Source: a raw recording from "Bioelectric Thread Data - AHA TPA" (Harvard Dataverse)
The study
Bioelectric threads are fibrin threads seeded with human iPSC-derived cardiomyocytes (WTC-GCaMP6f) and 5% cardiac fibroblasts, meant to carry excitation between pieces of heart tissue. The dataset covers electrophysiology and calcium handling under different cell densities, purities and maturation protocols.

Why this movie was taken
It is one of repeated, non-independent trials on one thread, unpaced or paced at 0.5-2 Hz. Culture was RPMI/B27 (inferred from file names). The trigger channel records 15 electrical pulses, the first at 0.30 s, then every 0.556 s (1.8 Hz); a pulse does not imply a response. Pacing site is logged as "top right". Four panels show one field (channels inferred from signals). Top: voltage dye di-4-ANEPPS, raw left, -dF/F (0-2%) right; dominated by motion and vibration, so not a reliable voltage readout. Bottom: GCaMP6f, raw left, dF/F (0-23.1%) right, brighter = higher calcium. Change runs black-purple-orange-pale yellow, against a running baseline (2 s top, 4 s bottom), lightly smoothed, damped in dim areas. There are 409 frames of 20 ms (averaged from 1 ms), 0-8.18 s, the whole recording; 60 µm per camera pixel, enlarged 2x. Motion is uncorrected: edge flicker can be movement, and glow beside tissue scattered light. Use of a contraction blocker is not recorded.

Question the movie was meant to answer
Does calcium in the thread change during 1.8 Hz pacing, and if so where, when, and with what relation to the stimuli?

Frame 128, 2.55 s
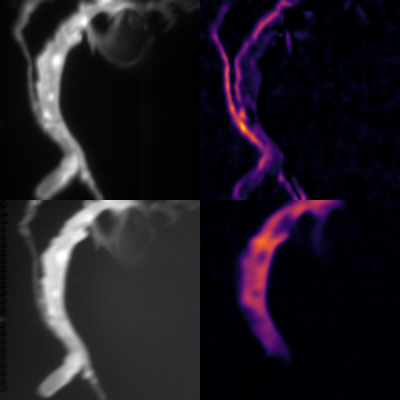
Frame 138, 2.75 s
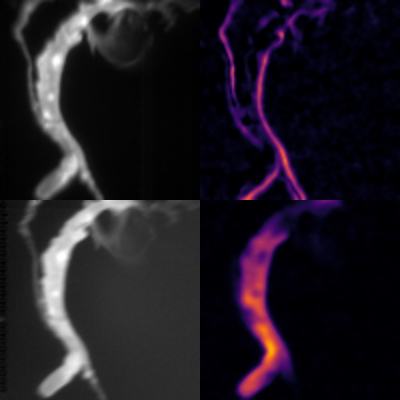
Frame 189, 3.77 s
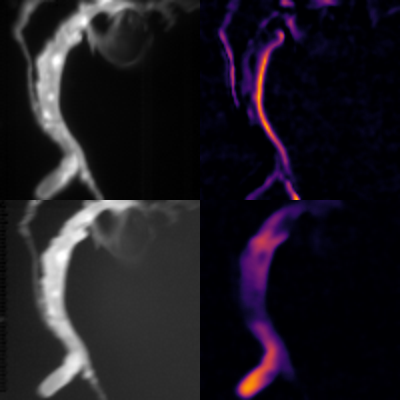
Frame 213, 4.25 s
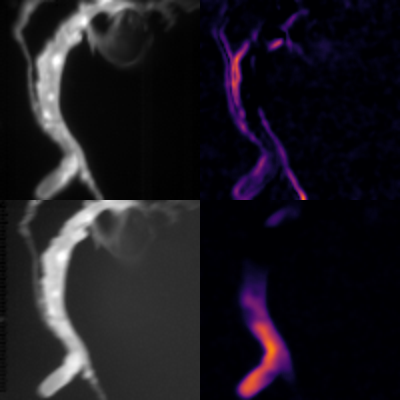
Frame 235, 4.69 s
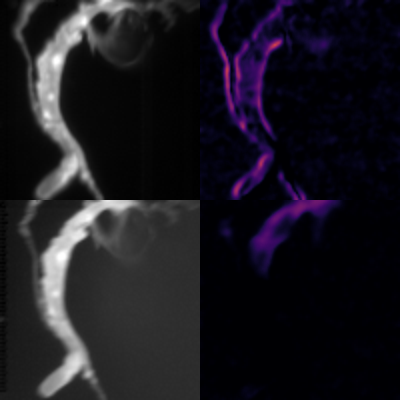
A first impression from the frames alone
The dropped beat may be caused by one short interval, not by a pure Wenckebach sequence. Seen: the upper end fires at about 3.23 and then 3.71 s, only about 0.48 s apart, because the pulse delay falls from 0.15 to 0.07 s. The sixth activation then dies in the upper arc by 4.1-4.2 s. Later beats arrive at about 0.55-0.56 s and all cross, with the arc time settling near 0.3 s. Inference: the arc's limit may lie between about 0.48 and 0.55 s, so that a premature input following a late fifth wave is enough to block. Classical Wenckebach needs a regular input; here the input interval changed. This weakens the reading in Note 12 and the summary.

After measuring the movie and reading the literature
Early wave dies when tissue ahead hasn't recovered
In a paced thread of human heart cells, one calcium wave reached a weak spot about 80 ms early and stopped there, apparently because the tissue ahead had not recovered, yet in another trial the same spot dropped beats although waves arrived perfectly regularly.

The decisive test, one premature stimulus during stable pacing, cannot be done on these files, so cause remains inferred; and three of the six blocks I found had no short input. With that said, the first reader's timing is right. At the upper end the intervals run 0.708, 0.557, 0.475 and 0.552 s, then 0.554-0.560 s. The 0.475 s beat, at 3.80 s, fades through the arc and leaves a 0.95 s gap below. The delay from pulse to upper end falls from 0.246 to 0.166 s at that beat.

The same sequence occurs in 021: delay 0.265 to 0.182 s, interval 0.473 s, block. Both fully measured intervals under 0.50 s were blocked (2 of 2). 019 opens with what looks like the same event, but its first onset is cut off by the file start.

The proposed fixed limit fails. In 013 the upper end fires every 0.565-0.577 s, yet the arc drops every third beat three times, with crossings growing from about 0.14 to 0.27 s: 3:2 Wenckebach at constant input. It then becomes 1:1 with input unchanged.

Time since the tissue just below the weak zone last fired orders both kinds of block: 6 of 6 blocked beats 0.282-0.308 s, 49 of 49 conducted at least 0.316 s, of which 20 lie below 0.40 s and are informative. Half-rise timing agrees. The ordering is fragile in size: one site pair is marginal, and in the dF/F panel a cut set without 013 misses one of its three blocks. In 020 the previous crossing was ordinary (0.190 s), so early arrival supplied the shortfall; a punctual wave would have had about 0.366 s, by arithmetic. In 013 slow crossing supplied it. Rate adaptation may contribute and is not excluded.

The early wave's origin is inferred: both movies change at the upper end from every second pulse to every pulse, with a long delay that shortens two beats later, as a second weak link upstream would do. At 2 Hz (024) the field is fed at 1.0 s and the arc never blocks, which does not test the limit.

Could processing make this? The 1 ms frames were averaged to 20 ms and the field projects a thick thread, so absolute onsets and the 10 ms margin are soft. An 80 ms shift and a missing beat are far larger, and appear in both raw and dF/F. The 8 s excerpt hides earlier pacing history.

One thread, dependent trials, calcium only. Two-level block is known clinically (PMC5783887) and recovery-set 3:2 block in models (PMC2720971). What is left is a directly imaged example in an engineered human thread.

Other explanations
1. Wenckebach at regular input. For: crossing lengthens 0.130, 0.146, 0.190 s before the drop in 020; 013 shows it plainly (0.14-0.15, 0.27, block; upper-end input 0.565-0.577 s). Against for 020: input was irregular, and a slower crossing (0.206 s) was followed by a conducted beat. Sole cause in 020: about 8%; mechanism in 013: about 85%.

2. Slow rate adaptation: long earlier cycles leave longer refractoriness, so the sixth wave might have died even on time. For: 013 goes from 3:2 to 1:1 at unchanged input; crossing at R about 0.42 s falls 0.273, 0.269, 0.255 s; its blocked beats (R up to 0.308 s) all precede its closest conducted ones (0.316, 0.319 s), so time and threshold are confounded there. Against as sole cause: post-pause beats in 020 and 021 conduct at R 0.346 and 0.345 s, below the 0.36 s of a punctual sixth wave; but these follow the pause, so history is not matched. As sole cause: about 15%; as contributor: about 50%.

3. Extra beat or changed entry site makes the short interval. Against: onset order from x=140 to x=92 is downward in every beat, and 020 and 021 share the same latency steps. The region beyond the field is unseen. About 7%. This would change the origin of the early wave, not its block.

4. Motion, baseline or projection artefact. Against: graded spatial decay and a whole missing beat downstream, in raw and dF/F. Below 2%.

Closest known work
Nearest: PMC5783887 (opened, whole): ECG case of alternating Wenckebach from two block levels, 2:1 proximal and Wenckebach distal. Same: two gates in series. Differs: patient AV node, levels inferred from the ECG, no early beat on leaving 2:1.

PMC2720971 (opened, passages): cable model with 2:1, 3:2 and 4:3 block as recovery nears the excitation threshold. Same: recovery-set block. Differs: simulation, one medium.

PMC11390567 (opened, passages): review; blocked premature beats can masquerade as AV block, and stable input must be checked. Same: the reader's logic. Differs: clinical ECG.

PMC4935945 (opened, passages): simulated dynamical Wenckebach block at a heterogeneity. Differs: spreading block, simulation.

Left as new: only the direct imaging of this sequence in an hiPSC thread. No such example was found in ten searches.

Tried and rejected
Fixed input limit of 0.48-0.55 s: rejected, as 013 blocks at 0.565 s (0.533 s for its first block at s30-38) and 020/021 conduct at about 0.51 s there after a pause. Previous crossing time alone: rejected, as 0.19 s precedes block in 020/021 while 0.25 s precedes conduction in 013.

Results against my reading: one site pair gives a 2 ms margin or slight overlap; the dF/F panel misclassifies 1 of 3 held-out 013 blocks; the 013 threshold is confounded with time; the 019 interval is at the file edge.

Failed or unused: weak onsets at s56-64 were mis-assigned in 013, so stronger sites were used; onsets at x≥150 were too noisy; the first kymograph script failed and was rerun; the voltage panel was not used.

